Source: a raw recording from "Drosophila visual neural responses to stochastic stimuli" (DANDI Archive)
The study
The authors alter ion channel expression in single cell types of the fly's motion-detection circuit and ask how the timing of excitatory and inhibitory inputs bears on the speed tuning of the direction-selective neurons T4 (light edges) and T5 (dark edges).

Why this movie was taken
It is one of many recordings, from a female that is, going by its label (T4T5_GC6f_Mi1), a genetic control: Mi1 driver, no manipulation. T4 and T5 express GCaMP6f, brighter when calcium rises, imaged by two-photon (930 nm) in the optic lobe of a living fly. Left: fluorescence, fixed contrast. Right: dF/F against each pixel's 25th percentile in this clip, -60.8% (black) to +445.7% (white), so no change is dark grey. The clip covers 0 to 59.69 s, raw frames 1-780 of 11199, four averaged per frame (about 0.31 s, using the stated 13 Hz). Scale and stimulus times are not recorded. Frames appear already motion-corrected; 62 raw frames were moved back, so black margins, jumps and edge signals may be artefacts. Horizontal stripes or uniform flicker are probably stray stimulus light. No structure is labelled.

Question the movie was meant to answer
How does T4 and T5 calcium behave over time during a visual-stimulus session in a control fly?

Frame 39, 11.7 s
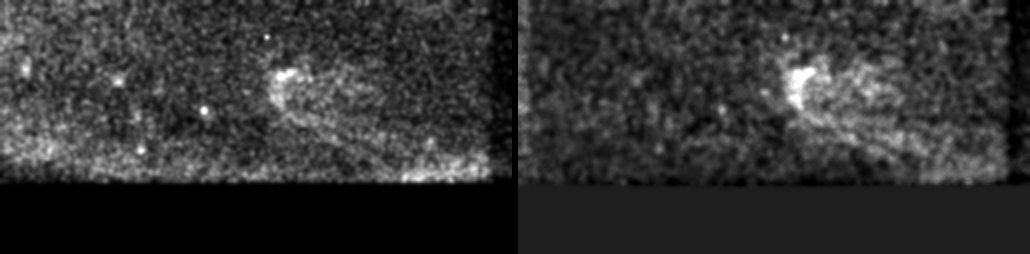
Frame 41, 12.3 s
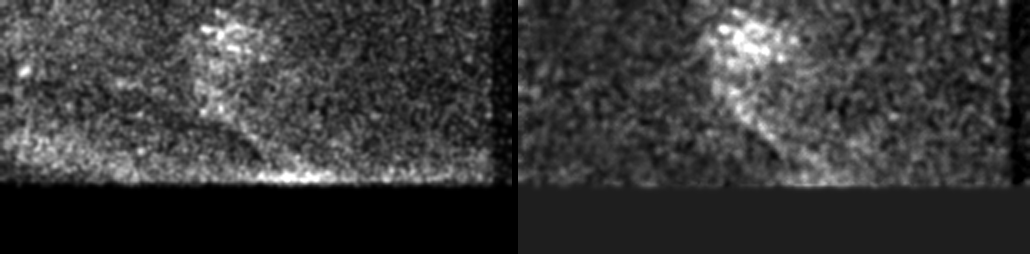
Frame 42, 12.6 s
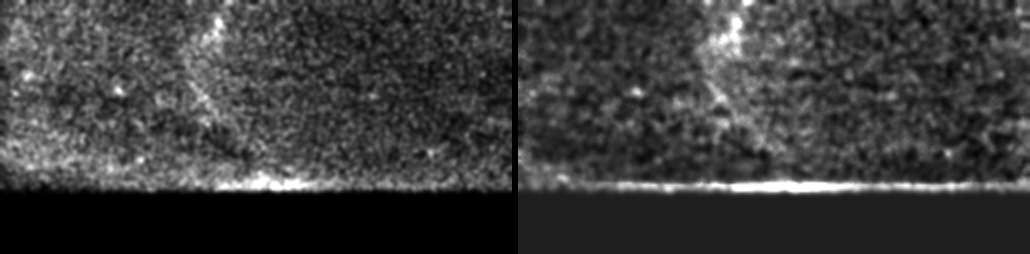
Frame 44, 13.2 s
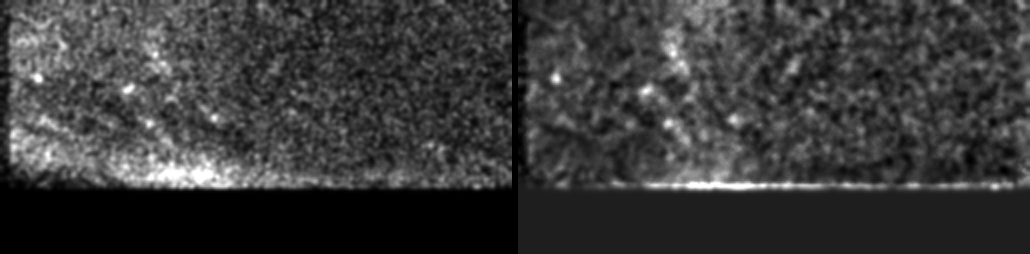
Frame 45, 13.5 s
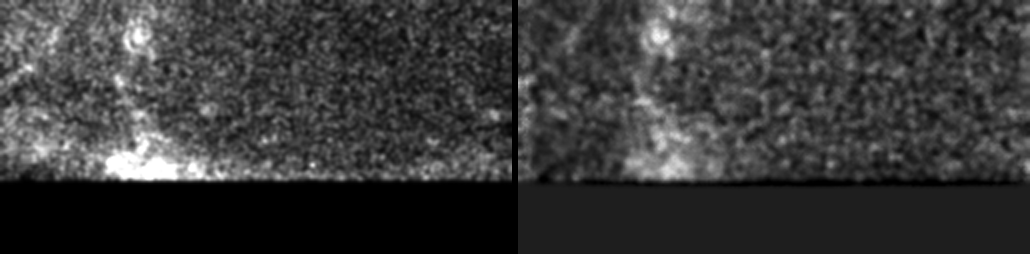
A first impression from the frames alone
The tilt of the calcium front stays the same when its direction reverses. Seen: at 11.7 s the deep active patch lies nearer the densely labelled end than the marginal foot. At 34.5 s, with travel reversed, the deep activity again lies nearer that end and the foot is farther out. At 12.3 s and 33.8 s, nearer the dense end, the same tilt is present but smaller, and by 13.5 s deep and marginal activity are almost level. The foot therefore trails in the first wave and leads in the third. Inference: a conduction or synaptic delay between compartments would make the same part lag in both directions. A tilt fixed in the tissue suggests instead that columns joining margin and deep neuropil fan out obliquely, so the front outlines the local retinotopic map. The notes report the reversal but not this conserved geometry.

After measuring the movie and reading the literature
Calcium front follows the wiring, not a delay
In one fly, when the response band crossed the visual brain first one way and later the other, the slanted band of activity kept the same slant, so the slant mostly reflects how the responding tissue is laid out and not a time lag between its parts.

Two tests the claim needs could not be run. The full recording with repeated sweeps was not available, and the cells joining margin and deep tissue cannot be identified without labels or a stimulus log. What follows rests on one sweep per direction in one fly, with partial repeats in others.

A fly's T4 cells signal moving bright edges. Their dendrites lie in the innermost medulla layer and their axons end in the lobula plate (PMC6797552). In this control fly a calcium band crosses the field twice in opposite directions, with a foot on the margin and a deeper patch nearer the densely labelled end. In 6 of 6 matched frame pairs the patch stays on that side when travel reverses. The offset is not identical: 67 against 96 px in one pair, 30 against 11 in another, and smaller in the topmost rows in the later sweep. Different T4 subtypes in each direction could explain that.

I timed the peak at every pixel after registration. Around mid-field, deep tissue is active about 0.6 s before the margin in one direction and 0.6 s after it in the other. The sign flips in 10 of 11 positions, against 24 of 44 in quiet windows. Arrival times in 100 blocks mirror each other (r -0.98, slope -1.01), although single pixels give a weaker match (r -0.67, slope -0.64). Half the summed arrival times, which isolates a fixed lag, gives a median of 0.003 s (95% -0.04 to 0.04), and 0.15 s lags added on purpose were recovered. Single positions scatter by up to 0.2 s, and a median lag under about 0.06 s would be missed.

So a fixed lag does not make the slant; position does. That is measured. That the band follows T4 columns from dendrite toward axon is inference. It draws on thin lines joining foot and patch, and on a margin that answers the two sweeps leaving the field brighter and barely the other two. Two separate maps lying in register would give the same timing.

Repeats: 2 of 5 other movies show the flip above their own null (8 of 8 and 11 of 12 bins). One does not (4 of 8), one is inconclusive (4 of 6), one is untestable.

Averaging four frames (0.31 s), scan timing and excerpting cannot make an offset that changes sign with direction. The short excerpt does limit the repeats.

T4/T5 retinotopy and the uncrossed medulla-to-lobula-plate path are in print, so this is ordinary. The source paper's full text was not available.

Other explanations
1. Conduction or synaptic delay between compartments. Predicts the same part lags in both directions. Against: opposite sign in 10 of 11 bins, median delay 0.003 s, injected delays of 0.15 s or more recovered. Not excluded: a median lag under about 0.06 s, or local lags up to 0.2 s. About 2% as cause of the tilt.

2. Motion or registration artefact. Predicts jumps of the whole frame. Against: shifts at most 8 px, offsets up to about 58 px at equal position, bright spots fixed while the band moves. About 1%.

3. Scan-line timing or four-frame averaging. Predicts the same sign in both directions, or blur. Against: sign flips; raw frame 77 ms, averaged frame 0.31 s, effect 0.6 s. Under 1%.

4. Chance or peak-picking in noise. Predicts flips at the quiet-window rate (24 of 44). Against: 10 of 11. Under 1% for the main movie.

5. Different T4 subtypes, in different lobula plate layers, drive the two sweeps. Predicts direction-dependent deep rows. Partly seen: smaller offset in rows 3-18 and weaker rows 18-46 in wave 3. About 30% as a contributor, under 5% as the whole cause.

6. Foot and patch are separate retinotopic maps (another T4/T5 part), not the same cells. Gives the same sum and difference, so this timing cannot separate it; the joining lines and silence at the foot in the two dim sweeps argue against. About 15%.

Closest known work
NEAREST, PMC6797552 (opened, passages): EM of the second optic chiasm. Same: T4 fibres run from lobula plate cortex through bundles to M10, turn 180 degrees and return to the lobula plate; medulla-to-lobula-plate axons do not cross. Differs: no activity. Left as new: only a functional bound on dendrite-to-deep timing.

PMC8769539 (opened, passages): GCaMP6f in T4/T5 axon terminals, ON and OFF edges in eight directions, receptive fields mapped; states T4/T5 are retinotopic. Differs: terminals only; no comparison of dendrite and axon timing by direction in the passages read.

PMC12488493 (opened, passages): T4 dendrites and columns mapped across the eye. Differs: EM and H2 electrophysiology, no front geometry.

PMC5047565 (abstract only): two-photon imaging of T4/T5 terminals; calls the lobula plate a topographic map.

Using opposite sweeps to cancel a fixed delay is general background knowledge; no opened paper was used to verify it.

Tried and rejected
- Fixed delay as cause of the tilt: rejected.
- Motion artefact: rejected after re-registration.
- Results that went against the reading and are kept: pixel-level r only -0.67 and slope -0.64, which block medians bring to -0.98 and -1.01; residual bin delays of -0.20 to +0.19 s; mid rows 0.04 s early; unequal offsets in pairs 40/113 and 44/109 and in rows 3-18.
- Withdrawn from my first version: rec_15982694 as a partial repeat. Its sign flips (4 of 8) do not beat its null (14 of 24), and its upper tissue leads the margin by a median 0.14 s.
- A reversed sense of tilt in other movies: not taken as refuting, because planes differ, but depth was not tested directly.
- The test the first reader asked for (many repeats in the full recording, connectome comparison) could not be run: only 60 s clips were available.

